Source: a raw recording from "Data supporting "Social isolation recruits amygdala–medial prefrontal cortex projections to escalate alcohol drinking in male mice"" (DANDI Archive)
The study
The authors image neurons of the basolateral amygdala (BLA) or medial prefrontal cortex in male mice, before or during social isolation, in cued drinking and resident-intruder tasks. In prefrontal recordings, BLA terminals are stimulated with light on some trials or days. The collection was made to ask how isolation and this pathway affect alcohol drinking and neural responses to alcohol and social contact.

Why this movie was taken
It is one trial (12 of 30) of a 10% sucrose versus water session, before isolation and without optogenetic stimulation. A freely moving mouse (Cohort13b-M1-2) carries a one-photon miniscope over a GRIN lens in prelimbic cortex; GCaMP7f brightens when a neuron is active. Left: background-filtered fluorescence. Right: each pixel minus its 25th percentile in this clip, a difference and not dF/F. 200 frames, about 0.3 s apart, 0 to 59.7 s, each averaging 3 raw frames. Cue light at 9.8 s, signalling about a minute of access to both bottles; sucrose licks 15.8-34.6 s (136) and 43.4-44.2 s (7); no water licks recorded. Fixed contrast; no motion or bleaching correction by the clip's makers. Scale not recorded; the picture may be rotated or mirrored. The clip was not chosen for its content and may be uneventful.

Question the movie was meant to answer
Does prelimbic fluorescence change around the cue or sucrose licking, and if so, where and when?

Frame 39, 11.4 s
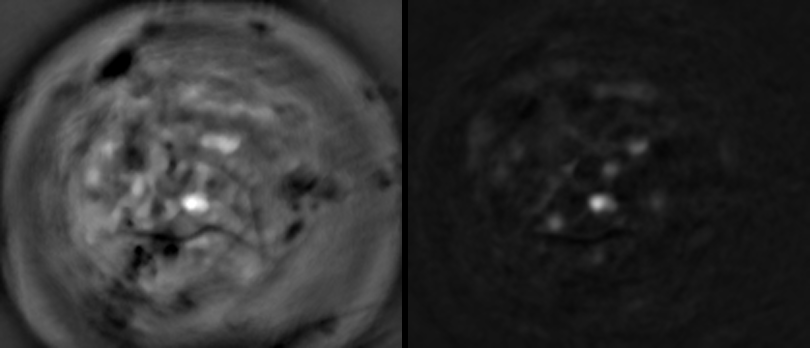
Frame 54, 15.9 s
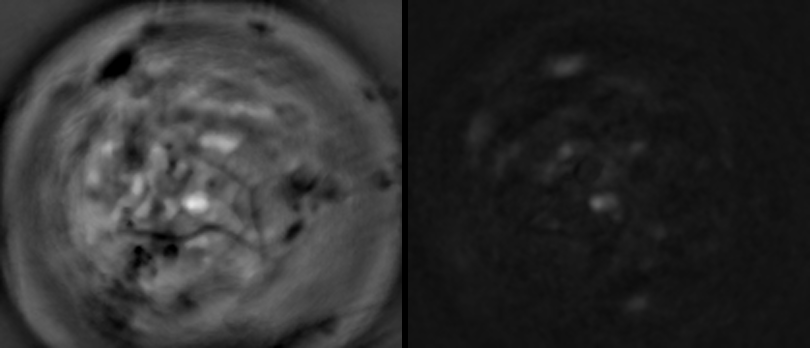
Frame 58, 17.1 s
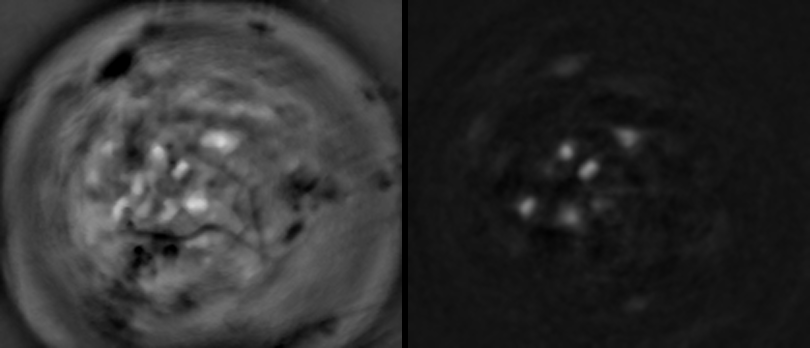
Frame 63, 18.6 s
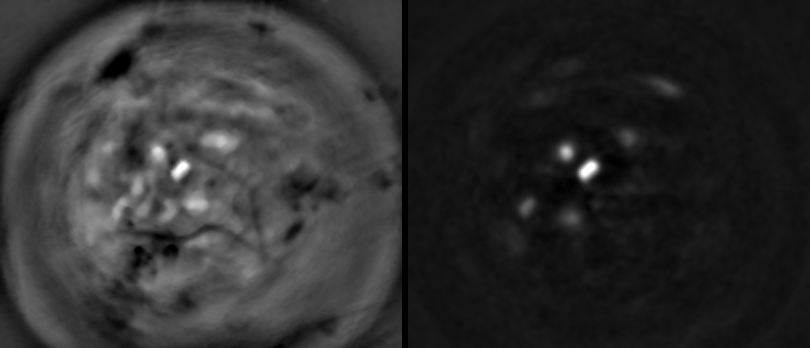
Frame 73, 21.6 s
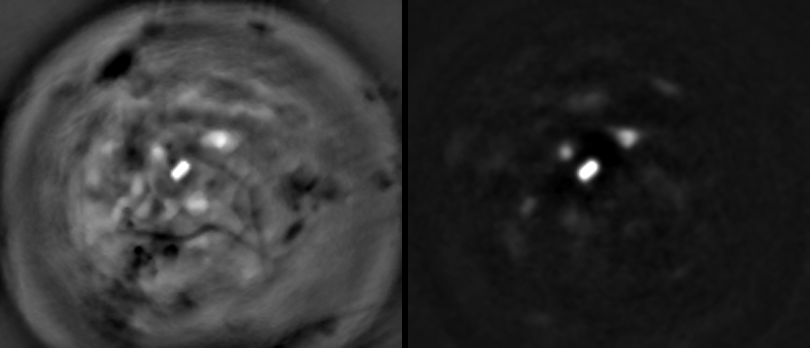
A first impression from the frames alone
Ensemble switch at the first lick: five sources switch on as the previous set drops faster. Seen: within about 1.3 s of the first lick at 15.8 s, five separate sources brighten together, one of them already weakly active. The dominant neuron, dimming smoothly until then, halves by 17.1 s. Inference: a competitive switch in prelimbic state, possibly through local inhibition, rather than simple addition of a reward signal. Caveats: a comparable cluster occurs near 56 s without licks, and the background filter can darken pixels near newly bright cells, which could exaggerate the drop.

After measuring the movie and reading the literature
Prefrontal cells light up when sucrose drinking starts
In the one trial examined, 6 of 31 prefrontal cells brightened within about two seconds of a mouse's first lick of sucrose, but the bright cell that was already fading kept fading at about the same steady rate, so there is no good sign that one group of cells shut the other down.

The tests that would settle a competitive switch, namely all 30 trials, unfiltered traces and behaviour video, could not be run here, and the one that could, a faster decline of the earlier dominant cell, came out against it.

As the mouse begins to lick sucrose at 15.8 s, 6 of 31 prelimbic sources rise within 2.1 s, against none in the 2.1 s before; 25 do not. They include the five named sources, one already faintly active. The image shifts by at most 0.05 px. The summed rise is the largest or tied largest in the clip, but the synchrony is modest: with sources shifted independently, an equal or larger peak appears in 13-33% of runs, a looser detector saw no excess, and clusters also occur near 42 and 57 s without recorded licks. The same mouse does much the same in another session. In three other mice no first bout is individually clear at 2.1 s. Jointly, the four other movies give p=0.0001-0.02 depending on window, and other mice alone mostly near 0.05. I therefore claim the rise for this mouse and a suggestive trend beyond it.

The dominant cell does halve by 17.1 s, but it had been losing 4.6 to 5.8 units per second for seconds. A line fitted before the lick predicts the next three seconds to about one unit. A steady fall looks proportionally faster as it nears baseline, and the filter adds a dark surround as the new cells brighten. After allowing for that surround the cell loses 7.7 units before and 8.1 after. The same test detects an added decay with a time constant of 2 s or faster, but a slower one could be missed. Against my reading, a distant source drops 2.9 then 4.6 units, acceleration is in the top 2% of times uncorrected and 5% corrected, and some decay measures in other movies are high. These are few sources and they disagree between movies.

My reading is that cells recruited around drinking onset joined ongoing sparse activity while an earlier cell finished its own decline. Cause and mechanism are untested; approach and arousal cannot be separated from licking.

The source paper reports sucrose-excited and sucrose-inhibited prefrontal neurons as bout averages. The nearest earlier paper, in rats, found mainly prelimbic neurons raising or lowering firing at lick-bout onset. Mixed ensembles are known in mouse dmPFC. What is real here is ordinary.

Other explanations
1. Competitive switch, local inhibition silencing the earlier set: about 5%. For: uncorrected acceleration top 2% (3 sources), top 5% with 2 sources after correction; rec_16131717 corrected 0.03 (2 sources); rec_16131727 has 13 of 63 fallers after the lick (0.01; 8 before) and summed decay 0.03; rec_16131734 raw acceleration 0.01 (15 sources), corrected 0.11. Against: dominant source 7.7 then 8.1 after correction; corrected rec_16131727 0.57 and rec_16131742 0.96; these counts show falls, not inhibition.

2. Chance alignment of a spontaneous cluster with the lick: about 20%. For: independent-shift synchrony p=0.13-0.33; clusters at 41.7 and 56.7 s; the finding was picked from this clip. Against: joint test without this movie p=0.0001-0.02.

3. Motion or focus artefact: under 3%. Shift at most 0.05 enlarged px; compact spots at fixed places.

4. Approach, posture or arousal instead of licking: not separable without video; included in the best explanation.

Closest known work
Nearest: PMC3622888 (opened, passages): rat mPFC, mostly prelimbic; many neurons change firing at lick-bout onset, with components showing increases or decreases acutely at onset and during the bout. Same: activity changes at drinking onset. Differs: rats, electrodes, trial averages. Left as new here: nothing established beyond a single-trial example.

PMC13633117 (opened, passages): same dataset; sucrose-excited and -inhibited mPFC neurons as bout averages; no decay analysis in the passages read.

PMC8277349 (opened, passages): mouse dmPFC two-photon; five ensembles for cue, sucrose and licking behaviour, one inhibited by the cue. Differs: head-fixed Pavlovian task.

PMC6472939 (abstract only): abrupt shifts of rat mPFC patterns between epochs of an odour span task.

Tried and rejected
A check: a loose onset detector counted noise and showed no lick excess; replaced by a stricter one after seeing that result, so detector choice is post hoc. Window length and threshold were varied afterwards.

A check: frame-difference measure invalid (unsigned wrap), not used. A check: decay print truncated, repeated in a check.

Matching sources between the two sessions of this mouse: weak registration (0.35), so no claim about the same cells.

PROCESSING: 3-frame averaging (0.3 s) blurs onset order and could make onsets look more simultaneous, but cannot create six separate rises. The spatial band-pass produces or enlarges dark surrounds and can produce false drops. Subtracting the 25th percentile shifts baseline only, but makes proportional decay look faster near zero. Display clipping hides the dominant source's early decay (to f31). Excerpting one trial of 30 could have produced the lick alignment by chance.

